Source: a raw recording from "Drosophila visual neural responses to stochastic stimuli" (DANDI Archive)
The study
The authors image neurons of the motion-detection circuit in the optic lobe of living fruit flies during visual stimulation. They alter ion channel expression in single cell types to ask how the timing of excitatory and inhibitory inputs sets the speed tuning of motion detection.

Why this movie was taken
It is one of many recordings, made to measure response dynamics of individual cell types in control and manipulated flies. This is a female control, no manipulation listed (Tm3_GC6f). Tm3 neurons, excitatory medulla inputs to the direction-selective T4 cells, carry GCaMP6f (brighter when calcium rises). One grey two-photon fluorescence panel, 930 nm excitation. The clip covers 0 to 59.69 s, 195 frames about 0.31 s apart, each averaging 4 raw frames (5697-6476 of 11369; 13 Hz assumed, although the series header says 3 Hz), so fast changes are blurred. Visual stimuli were used in the session, but what was shown during this clip and when is not stored. Stripes or uniform flicker are probably stray stimulus light. Frames appear already motion-corrected, so black margins and jumps can occur; 2 raw frames were moved back. Smoothing 1 px, fixed contrast, enlarged 2x; no bleaching correction. Scale and orientation unknown. The excerpt was not chosen for its content and may be uneventful.

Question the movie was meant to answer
Does Tm3 calcium fluorescence change over time during the session, and if so where and with what time course?

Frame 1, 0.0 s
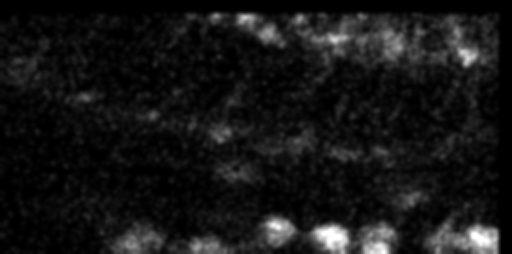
Tm3 neurons carry light-increment signals through the fly's medulla to T4, the first direction-selective cells of the ON pathway. From other work, each Tm3 has a cell body outside the medulla neuropil, arbors in the outer medulla layers, and an axon that forms boutons in the deep medulla, where T4 dendrites lie, before continuing to the lobula. L1 drives it: brightening reduces L1's inhibitory glutamate release, GABAergic inhibition also shapes the response (PMC6845231), and Tm3 depolarizes, calcium enters and its terminals release acetylcholine onto T4. Tm3's speed relative to T4's other inputs, including inhibitory ones, helps set which motion speeds T4 prefers. This control recording asks how Tm3 calcium evolves over time, as a baseline for flies with altered channels.

GCaMP6f marks three tiers of Tm3 structures here: a row of rounded, separate swellings along one edge, a faint, broken middle layer, and a patchy band along the opposite edge. The swellings are smooth and about twice as wide as the band's spots, so they are more probably cell bodies than boutons. The other two tiers probably represent different medulla layers, but unknown orientation leaves their identity open. The swellings are brightest, yet differ from one another. One frame cannot tell higher calcium from more indicator, more membrane or better focus, so whether any Tm3 is active now remains undetermined.

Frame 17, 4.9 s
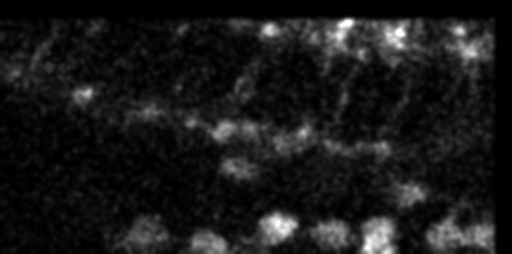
Tm3 calcium probably fell and then rose across many columns. The swellings, middle layer and patchy band all dim until about 2.5 s and recover little by 4.0 s, but by 4.9 s most brighten together. The middle layer gains most, going from broken traces to a nearly continuous row, and thin neurites appear between it and the band. These neurites suggest that the two tiers are layers of the same columnar cells.

A shared rise within a second fits a common drive, such as a light increment relieving many Tm3 cells of L1's inhibition, but the stimulus is unknown. The swellings do not follow uniformly: some recover or brighten, while one of the brightest at the start stays dimmer. This could mean different calcium histories between cells. However, the 4.9 s frame is shifted, and the band's bright spots are rearranged, so a change of focal plane may explain part of the rise, including the newly visible neurites. Sustained brightness in the same structures would favour calcium.

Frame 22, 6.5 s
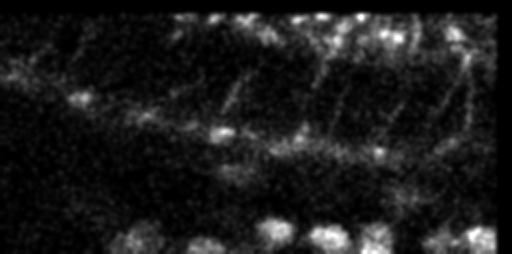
Tm3 arbors keep the raised signal reached at 4.9 s, which makes a shared calcium rise more likely, although the focal plane is also drifting through the columns. The middle layer, followed spot by spot, stays at two to three times its level before 4 s throughout these 1.6 s, and the neurites brighten further. A common drive that lasts fits this better than one passing shift.

Focus still contributes. Different neurites come into view between the patchy band and the middle layer, new spots line the band's outer edge, and the two isolated patches beyond the middle layer fade. The rounded swellings trade places too: those brightest at 4.9 s dim while one central swelling and another at the row's end recover, as expected if the plane moved briefly and returned.

The neurites, most distinct at 6.5 s, strengthen the case that band and middle layer are two arbor levels of the same columnar cells. The large swellings lie beyond both, with the isolated patches scattered between, which fits cell bodies in the cortex.

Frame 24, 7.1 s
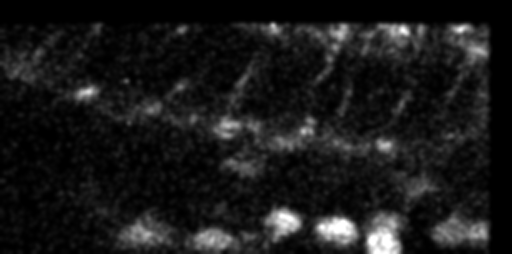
Tm3 arbors hold the raised level they reached near 4.9 s; nothing new is added while the tissue moves through the imaging plane. The middle layer's distinct spots smear at 6.8 s and return sharp at 7.1 s in the same order along the row, as expected when fixed arbors move while frames are averaged, and its summed signal changes little. Neurite segments in the centre sharpen by 7.1 s, while those at the row's end, and the stretch of middle layer beneath them, fade. The patchy band is partly displaced out of the field, so its apparent loss says nothing about calcium.

The rounded, probable cell bodies behave differently from one another: the central ones mostly dip or hold at 6.8 s, then brighten by 7.1 s, while the one at the row's end, which had brightened earlier, dims and is partly cut off. Bodies this large should be less sensitive to small focal shifts than thin neurites, so a slow somatic calcium rise during the raised arbor phase is possible, though movement could produce the same change in one frame.

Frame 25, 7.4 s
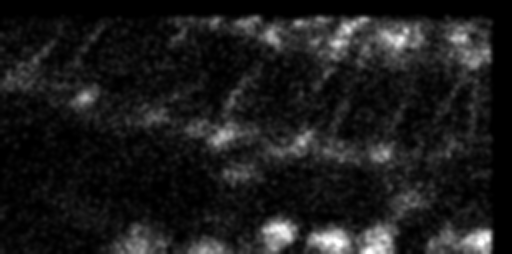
Tm3 arbors still hold their raised signal; what changes is the medulla's position relative to the imaging plane. The patchy band, mostly lost from view at 7.1 s, returns with bright clusters, confirming that its loss came from displacement. The same move carries the probable cell bodies partly out of view, so the apparent dimming of the lower, brighter one of a stacked pair is mostly truncation.

The middle layer keeps its sequence of spots, which soften without losing summed signal, while central neurites fade and others at both ends become clearer. Such exchange fits different parts of fixed, slanted arbors entering focus, probably as the brain moves, on top of an arbor calcium level that is not changing.

The central bodies' brightening at 7.1 s does not clearly build, and the row-end body is bright again once it is back in view. A somatic calcium rise therefore cannot be confirmed over this single step.

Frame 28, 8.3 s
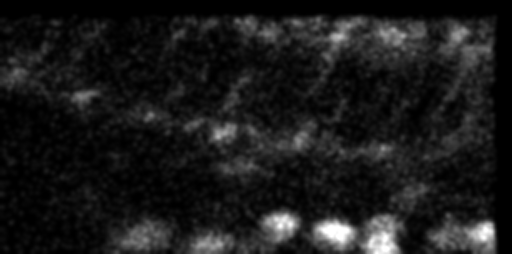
Tm3 arbors dip within their raised phase at the end of this interval while the probable cell bodies stay bright, a split not seen so clearly before. The arbors hold their brightness to 7.7 s, and one neurite sharpens into a nearly continuous process running from the patchy band almost to the middle layer, the best evidence yet that both tiers belong to the same columnar cells. Over the next two frames the band, the middle layer and most neurites fade in step, by about a quarter in the middle layer and more in the band, with many spots still recognizable in place. The middle layer nevertheless stays about twice as bright as before 4 s.

A shared calcium dip in the arbors, as when L1's inhibition briefly returns, could produce this, since somatic calcium often changes less or more slowly. The bodies' crisp outlines argue against general blur. A small axial shift would also weaken thin processes more than thick bodies, so focus cannot be excluded. Continued dimming with the same spots in focus would favour a lasting fall.

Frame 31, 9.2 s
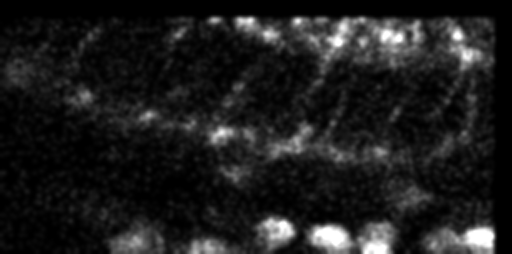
Tm3 arbors regain their raised signal, so the dimming at 8.3 s was a brief dip rather than the end of the shared rise. A momentary drop in drive could do this, since the cell bodies stayed sharp through the dip; a short axial shift remains possible. By 8.6 s the same neurites are back, thinner and sharper than before, and by 9.2 s several parallel processes span much of the gap between the patchy band and the middle layer, including two near the row's end. This regular spacing fits one columnar cell type repeated across neighbouring columns.

The band gains most, with broad patches resolving into compact bright spots, probably small varicosities or branch clusters. One pair separates at 8.6 s, merges at 8.9 s and separates again at 9.2 s, as expected if sharpness is fluctuating, and more of the band enters view as the probable cell bodies slip out. The middle layer gains about a third and the central bodies brighten only slightly. Calcium probably recovers in both arbor levels, with better focus enlarging the band's share.

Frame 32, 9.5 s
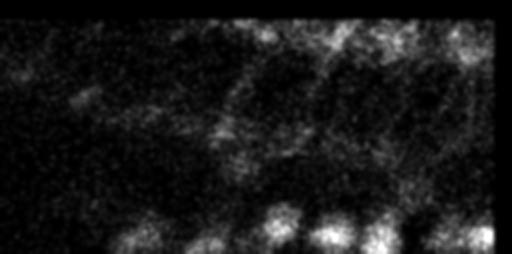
Tm3 arbors lose their brightness within one frame, probably because a real calcium fall coincides with movement while the raw frames were being averaged. The movement is plain: the band's compact varicosities blur back into broad patches, the probable cell bodies soften and spread toward the middle layer, and the stacked pair merges.

Blur alone does not account for the loss. Smearing spreads light without removing it, yet the middle layer loses about half its summed signal and the neurites about 40%, while the visible bodies lose at most about a fifth and the band about a quarter. The middle layer breaks into faint fragments and the parallel neurites near the row's end nearly vanish, although one central neurite keeps its path. Loss of excitation, such as returning L1 inhibition, could lower arbor calcium this quickly, with the bodies lagging. An axial shift could also take thin processes out of focus, so sharp frames with the middle layer still dim would be the test.

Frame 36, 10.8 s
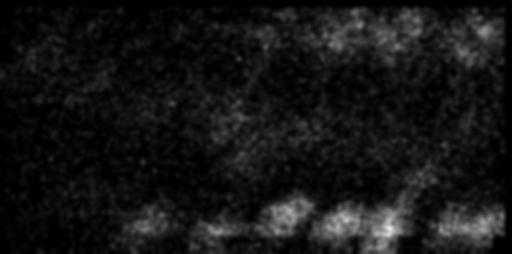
Tm3 arbors complete a shared calcium fall before movement disrupts the view. By 9.8 s the band's varicosities and the cell-body outlines are sharp once more, but the middle layer regains little and stays well below its 9.2 s level, which supports a real fall beginning near 9.5 s. From 9.8 to 10.5 s the band's bright spots keep their order but dim step by step, and the middle layer and neurites weaken too. The probable cell bodies stay bright.

Loss of excitation could lower calcium in the arbors over this second, with the somata responding less or later. However, one neurite below the band becomes clearer by 10.5 s as the isolated patches broaden, so slow focal drift could also contribute.

At 10.8 s arbors and bodies weaken together, and the bodies smear into one another, which points to tissue movement. A streak now joins one body to a nearby patch; it may be a cell-body fibre or simply smear.

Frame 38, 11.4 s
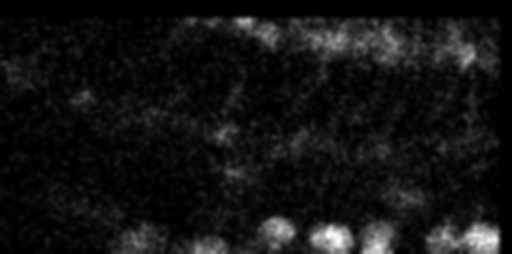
Tm3 arbors stay in a low-calcium state as the medulla settles, although the cell bodies regain definition. By 11.1 s the bodies are separate and round again, so their weakening at 10.8 s was largely movement. The middle layer returns only as a faint row of spots, at about 40% of its 9.2 s level, and the neurites are similarly weak, so the fall that began near 9.5 s has persisted through the movement. The streak at 10.8 s is gone, leaving a patch detached from the nearby body, so it was probably smear rather than a cell-body fibre.

From 11.1 to 11.4 s much of the middle layer dims a little more, most clearly near the row's end, where the oblique lower part of a neurite also fades. A few spots become more compact, which points to a small focal shift. The row-end and some central bodies remain relatively bright, so their calcium may be decaying more slowly than that of the arbors.

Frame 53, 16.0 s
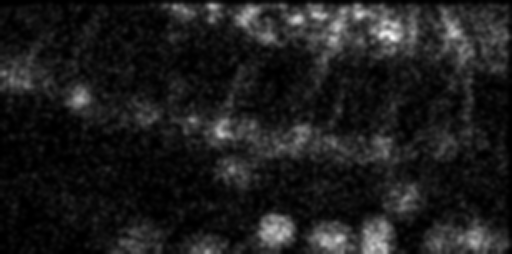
Tm3 arbors probably undergo a second shared calcium rise here, about ten seconds after the first. The middle layer stays faint until 13.5 s, when several probable cell bodies have dimmed as well. By 14.5 s the middle layer is recovering. By 15.4 s it is a nearly continuous row, more than twice its earlier brightness, the far side of the band is bright and several neurites stand out. Most of this gain persists at 16.0 s, with spots in much the same order.

Common excitation, such as relief from L1's inhibition, would raise calcium in both arbor levels over many columns. Varicosities on the side of the band facing the neurites differ: they dim briefly at 15.1 and 15.7 s before joining the rise at 16.0 s. The cell bodies are also uneven. Two central ones brighten, another and the row-end pair do not, and the isolated patches brighten. Slow drift that brings some structures into focus could explain that mixture, so part of the arbor gain may be focal. The stimulus remains unknown.

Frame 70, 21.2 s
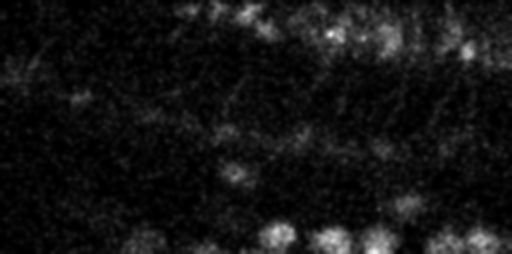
Tm3 arbors probably undergo a shared calcium fall at the end of this interval. The raised state reported at 16.0 s largely persists to 17.8 s, dips in the band and parts of the middle layer at 18.5 s, and recovers to its brightest at 19.4 s. By 20.3 s the band, middle layer and neurites have dimmed together, and at 21.2 s the middle layer is only a faint trace of the same spots.

Blur explains this poorly: at 21.2 s the probable cell bodies remain distinct, several thin neurites are still traceable, and the dimming spans both arbor levels. Loss of excitation, such as returning L1 inhibition, could lower arbor calcium by more than half. The bodies lose about a quarter from their own peak near 19.4 s, so they may share the change weakly. The 18.5 s dip, with neurites still visible, resembles the one at 8.3 s, since both come about a second before the last bright frames of the high phase; this suggests drive that fluctuates in a set pattern. However, one isolated patch becomes more compact as the arbors fade, so a focal shift may contribute.

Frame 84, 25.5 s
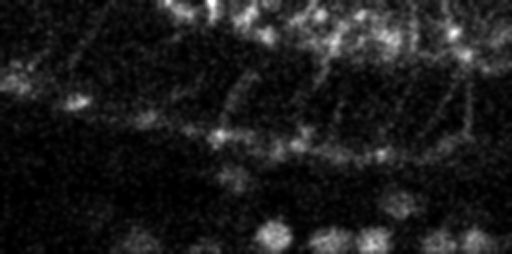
Tm3 arbors probably undergo another shared calcium rise, and its timing suggests a repeating drive. From 21.2 to 24.0 s both arbor levels stay low although the same neurites remain traceable, supporting the decline noted earlier as a real fall. The middle layer and the far side of the band begin rising between 24.3 and 24.9 s, and by 25.5 s varicosities, middle-layer spots and neurites are bright across many columns. The probable cell bodies roughly hold, so the gain appears first in the arbors.

Similar rises came near 4.6 and 14.5 s and falls near 9.5 and 20 s, roughly five seconds high and five low if the assumed frame rate is right. Three rises this evenly spaced are hard to attribute to chance movement. Alternating light and dark could do this by relieving and restoring L1's inhibition, but the stimulus is unrecorded. The isolated patches soften as the arbors sharpen, so a focal shift recurring with each rise still cannot be excluded.

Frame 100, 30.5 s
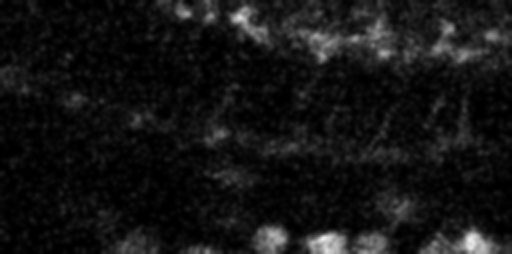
Tm3 arbors probably hold raised calcium for about four seconds, then lose it together. Band, middle layer and neurites stay bright from 25.5 to 29.5 s apart from a dip near 28.6 s, strongest in the varicosities facing the neurites, and all are dimmer at 30.5 s. This matches the falls near 10 and 20 s, and the dip repeats those at 8.3 and 18.5 s, strengthening the case for a drive repeating about every ten seconds, if the assumed frame rate is right.

Blur is a poor explanation: neurites near the row's end remain traceable at 30.5 s, and the probable cell bodies stay distinct. Two of the bodies brighten through the high phase, peak near 29.5 to 29.8 s and are still bright as the arbors fade, as a slower somatic calcium signal would. Part of their gain comes in one step at 25.8 s and is probably focal.

In other recordings Tm3 responds transiently to light flashes (PMC6845231), so the simple light-dark alternation suggested at 25.5 s fits this plateau less well than seconds of flicker or motion followed by a pause. That would re-excite Tm3 repeatedly. The stimulus remains unknown.

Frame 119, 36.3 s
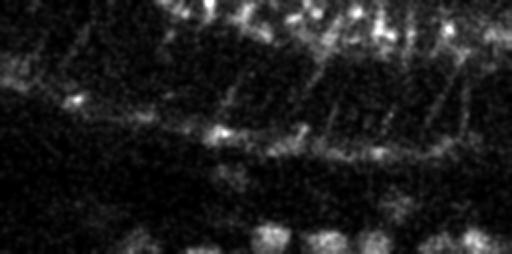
Tm3 arbors probably undergo a fourth shared calcium rise, about ten seconds after the last, which strengthens the case for a repeating drive. Both arbor levels stay low until 33.2 s, when most neurites are barely traceable. The middle layer, the neurites and the far side of the band begin to recover together by 34.2 to 34.5 s; by 36.3 s all are bright across many columns. The probable cell bodies gain only about 10 to 20% over the same time.

A build-up over two to three seconds is slower than GCaMP6f's own rise. It would fit excitation that recurs and accumulates, as with flicker or motion, better than one light step, though the stimulus is unknown.

The band is not uniform. While its far side gains, varicosities on the side facing the neurites fall below their resting level between 34.8 and 35.7 s, then jump up at 36.3 s. These branches may carry a higher resting calcium that can drop as well as rise, or belong to a sublayer with different input; a focal shift accompanying the rise could also redistribute the spots.

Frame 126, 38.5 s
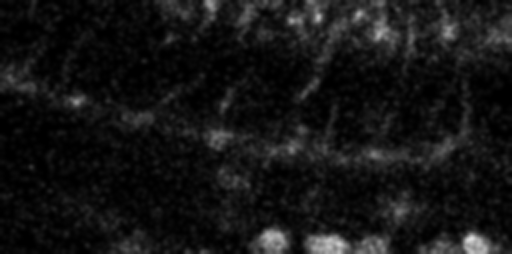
Tm3 arbors lose part of their raised calcium here, in a fluctuating way rather than as a full return to the low state. The band is brightest at 36.3 to 37.2 s, then dims over about a second. The middle layer weakens by 37.5 s, partly regains its spots at 37.8 s and is dimmer again at 38.5 s, yet it remains nearly twice as bright as in the preceding low phase. Varicosities facing the neurites fall furthest, to well below their low-phase level. The probable cell bodies stay bright and distinct, and a central neurite keeps its path below the band, so blur alone is a poor explanation. Changing sharpness along neighbouring neurites still points to small focal shifts.

Such ups and downs could mean that Tm3's drive itself fluctuates within each high phase, as flicker or motion would produce. The timing, about eight and a half seconds into the ten-second cycle, matches the dips at 8.3, 18.5 and 28.6 s, each of which recovered before the phase ended. Recovery before about 40 s would favour another such dip; continued low signal would make the rhythm less regular.

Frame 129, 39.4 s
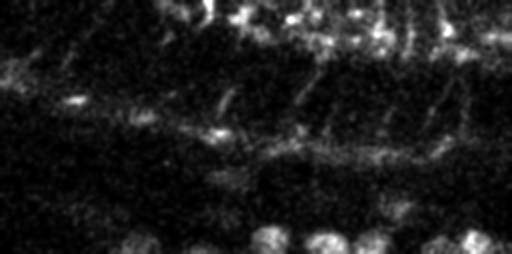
Tm3 arbors probably regain calcium here, so the decline to 38.5 s now looks more like a dip within a high phase, as at 18.5 s, than its early end. The band brightens over successive frames from 38.8 to 39.4 s, many of its earlier spots strengthening in place, which favours renewed or fluctuating excitation over tapering drive or steady adaptation. The middle layer gains less, mainly in a few compact spots.

Focus also improves, so the calcium gain may be smaller than it looks. By 39.4 s the band's varicosities are sharply separated, and additional ones appear on the side facing the neurites. One neurite near the row's end emerges, blurs at 39.1 s and returns thin and crisp, while neighbours fade or look shorter. The probable cell bodies stay bright and enter view slightly more fully, showing that the tissue moved. A fall near 40 s, as after the earlier high phases, would support the ten-second rhythm.

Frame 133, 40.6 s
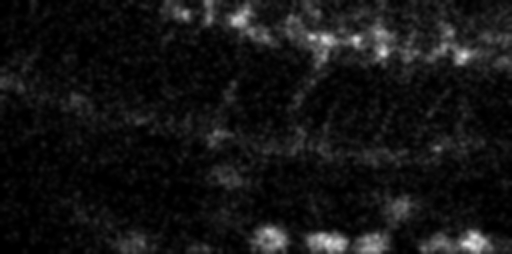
Tm3 arbors probably lose calcium together here. This fall near 40 s was expected from the ten-second rhythm and supports reading the decline to 38.5 s as a dip within the high phase. Both arbor levels weaken stepwise from 39.7 to 40.6 s, leaving the middle layer a faint trace in its former place. A loss over about a second fits drive stopping or dropping sharply, with GCaMP6f decay smoothing the fall.

The band fades unevenly: many varicosities on its far side dim strongly, while several facing the neurites stay compact and bright. This roughly reverses the redistribution seen during the rise at 36.3 s, so far-side branches may be more responsive and the others brighter at rest, though a recurring focal shift could mimic that.

The probable cell bodies dim only modestly and stay distinct, and the central neurite remains traceable, so blur alone is unlikely. Neighbouring neurites still change in sharpness, so movement contributes.

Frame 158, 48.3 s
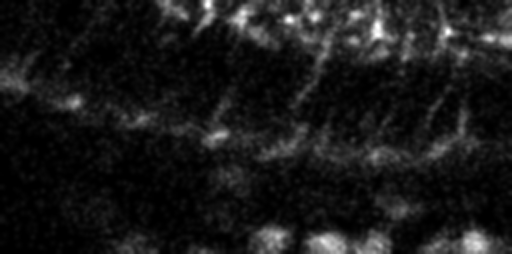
Tm3 arbors probably undergo a fifth shared calcium rise, after a low phase of nearly four seconds. Its onset between 44.0 and 44.9 s fits the ten-second rhythm and strengthens the case for a repeating drive. Both arbor levels stay low to 43.7 s. The middle layer, neurites and far side of the band then more than double together within about a second, faster than in the previous rise, and the gain persists to 48.3 s. The middle layer near the row's end continues to build after the rest. The probable cell bodies also brighten, by roughly half from their lowest point, some of them more slowly than the arbors, which suggests a weaker calcium change in the same cells.

Focus still contributes: one long neurite appears at 47.1 s and is mostly lost by 48.3 s. Far-side varicosities again dominate the band. Those facing the neurites brighten at 45.8 s but then drop below their low-phase level at 47.1 to 47.7 s while the middle layer stays high. This supports the suggestion at 40.6 s that they are relatively bright at rest and follow a different time course.

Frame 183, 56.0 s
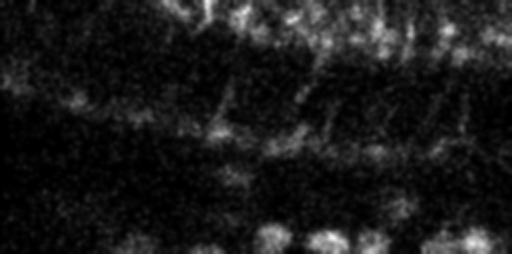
Tm3 arbors probably complete another calcium cycle: a shared fall near 50 s, nearly four seconds low, then a sixth shared rise. Both arbor levels remain bright at 49.5 s, are clearly dimmer by 50.8 s and stay faint to 53.8 s, when row-end neurites nearly vanish. By 54.8 s the far side of the band and the middle layer have both partly recovered, and this gain has grown at 56.0 s. The timing matches the ten-second rhythm, making recurring visual drive more likely than chance movement, though the stimulus remains unknown.

The probable cell bodies stay distinct but follow the cycle weakly and late: they are still fairly bright at 50.2 s, fall by about a third by 53.5 s and recover only partly to 56.0 s. At 56.0 s the isolated patches are only slightly brighter than at 52.3 s, while the arbors have roughly doubled, which weakens the idea that each rise is only a recurring focal shift. While far-side varicosities dim most during the fall, those facing the neurites persist near their resting level and change little at 54.8 s as the far side recovers.

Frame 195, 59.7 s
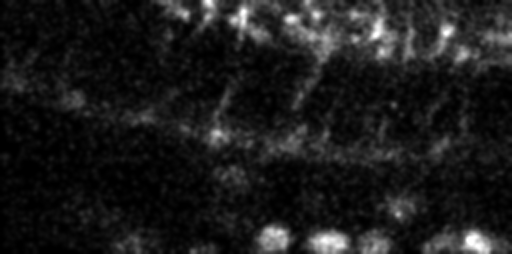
Tm3 arbors probably stay in their sixth high-calcium phase to the end of the clip, with fluctuations. The band and middle layer weaken at 56.6 s, recover, dip at 57.8 s, and are bright together at 58.2 to 58.5 s, when neurites are also clear near the row's end. The middle layer then dips again to 59.1 s, rises with the whole band at 59.4 s and is dimmer in the last frame, while the band's varicosities remain bright and compact.

A fall was due near 60 s, and earlier high phases also ended with a dip and a last brief peak, so the final dimming could be its start. But it is a single frame in one arbor level, and an isolated patch sharpens at the same moment, so a focal shift is also possible. The clip ends before this can be settled.

Overall, Tm3 calcium probably rises and falls about every ten seconds in both arbor levels across many columns. Most of the probable cell bodies follow with a smaller, later change, and brighten again here toward 59.4 s. Recurring visual drive fits best, but without stimulus timing or a motion-independent reference it remains an inference.

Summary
Tm3 neurons relay light increments to T4: brightening relieves L1's inhibition, Tm3 depolarizes, and calcium entry drives acetylcholine release. The two GCaMP6f-labelled tiers joined by parallel neurites are probably two arbor levels of Tm3 cells in neighbouring columns. The rounded, separate profiles are probably cell bodies, though unknown orientation leaves this open.

Both arbor levels probably rose and fell together about every ten seconds. Rises came near 4.6, 14.5, 25, 35, 44.6 and 54.8 s; falls came near 9.5, 20, 30, 40 and 50 s. High phases shared detail as well as timing: dips near 8.3, 18.5, 28.6, 38.5 and 48.9 s were each followed by a last peak about a second later and then the fall. Tissue movement blurred or displaced the first cycle (for example at 7.1, 9.5 and 10.8 s), but the middle layer's fall at 9.5 s was far larger than blur would cause. The clip ends during the sixth high phase. Two other control flies of the same dataset show a similar alternation of about ten seconds, so recurring visual drive fits best, although the stimulus is not recorded.

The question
Yes, with limits. Tm3 fluorescence changes over time, probably through calcium: about 2.4- to 2.8-fold in the middle layer, similarly in the neurites, and about twofold in the far side of the band. It stays high for roughly five seconds and low for four to five. Rises take from under one to about three seconds; falls take about one. Most of the probable cell bodies follow weakly, by about 1.1- to 1.6-fold in most cycles, and about one second later.

Frames at 16.0, 25.5, 36.3, 48.3 and 56.0 s show high phases; 13.5, 21.2, 33.2, 43.1 and 53.5 s show low ones. Focal movement, absent stimulus times and no calcium-independent marker limit the answer. If the header's 3 Hz is right, all durations are about four times longer. Response speed cannot be measured here.

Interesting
First, the rounded bodies follow the arbors with a smaller and later change, brightest at the end of each high phase. Slow somatic calcium in Tm3 could explain it. I am moderately sure, because one dimmer body goes the opposite way, so a recurring focal shift is not excluded. A z-stack tracing the neurites, with a calcium-insensitive red marker, would identify the bodies and correct for focus.

Second, varicosities on the side of the band facing the neurites behave differently from the far side. They are relatively bright in low phases and repeatedly drop below that level in high phases (for example at 15.7, 38.5 and 47.4 s) while the middle layer and far side stay raised. Another control fly shows the same contrast, so I am fairly sure of the difference, but not of its cause. Sublayers may differ in input or resting calcium, or another labelled cell type may contribute. Sparse labelling of single Tm3 cells, compared with connectome maps of L1 synapses, would help.

Third, the high phase is a plateau with fluctuations, although Tm3 responds transiently to light flashes in other work (PMC6845231). Flicker or motion lasting about five seconds, then a pause, would fit. My confidence is low without the stimulus record; unaveraged imaging aligned to it would test this.

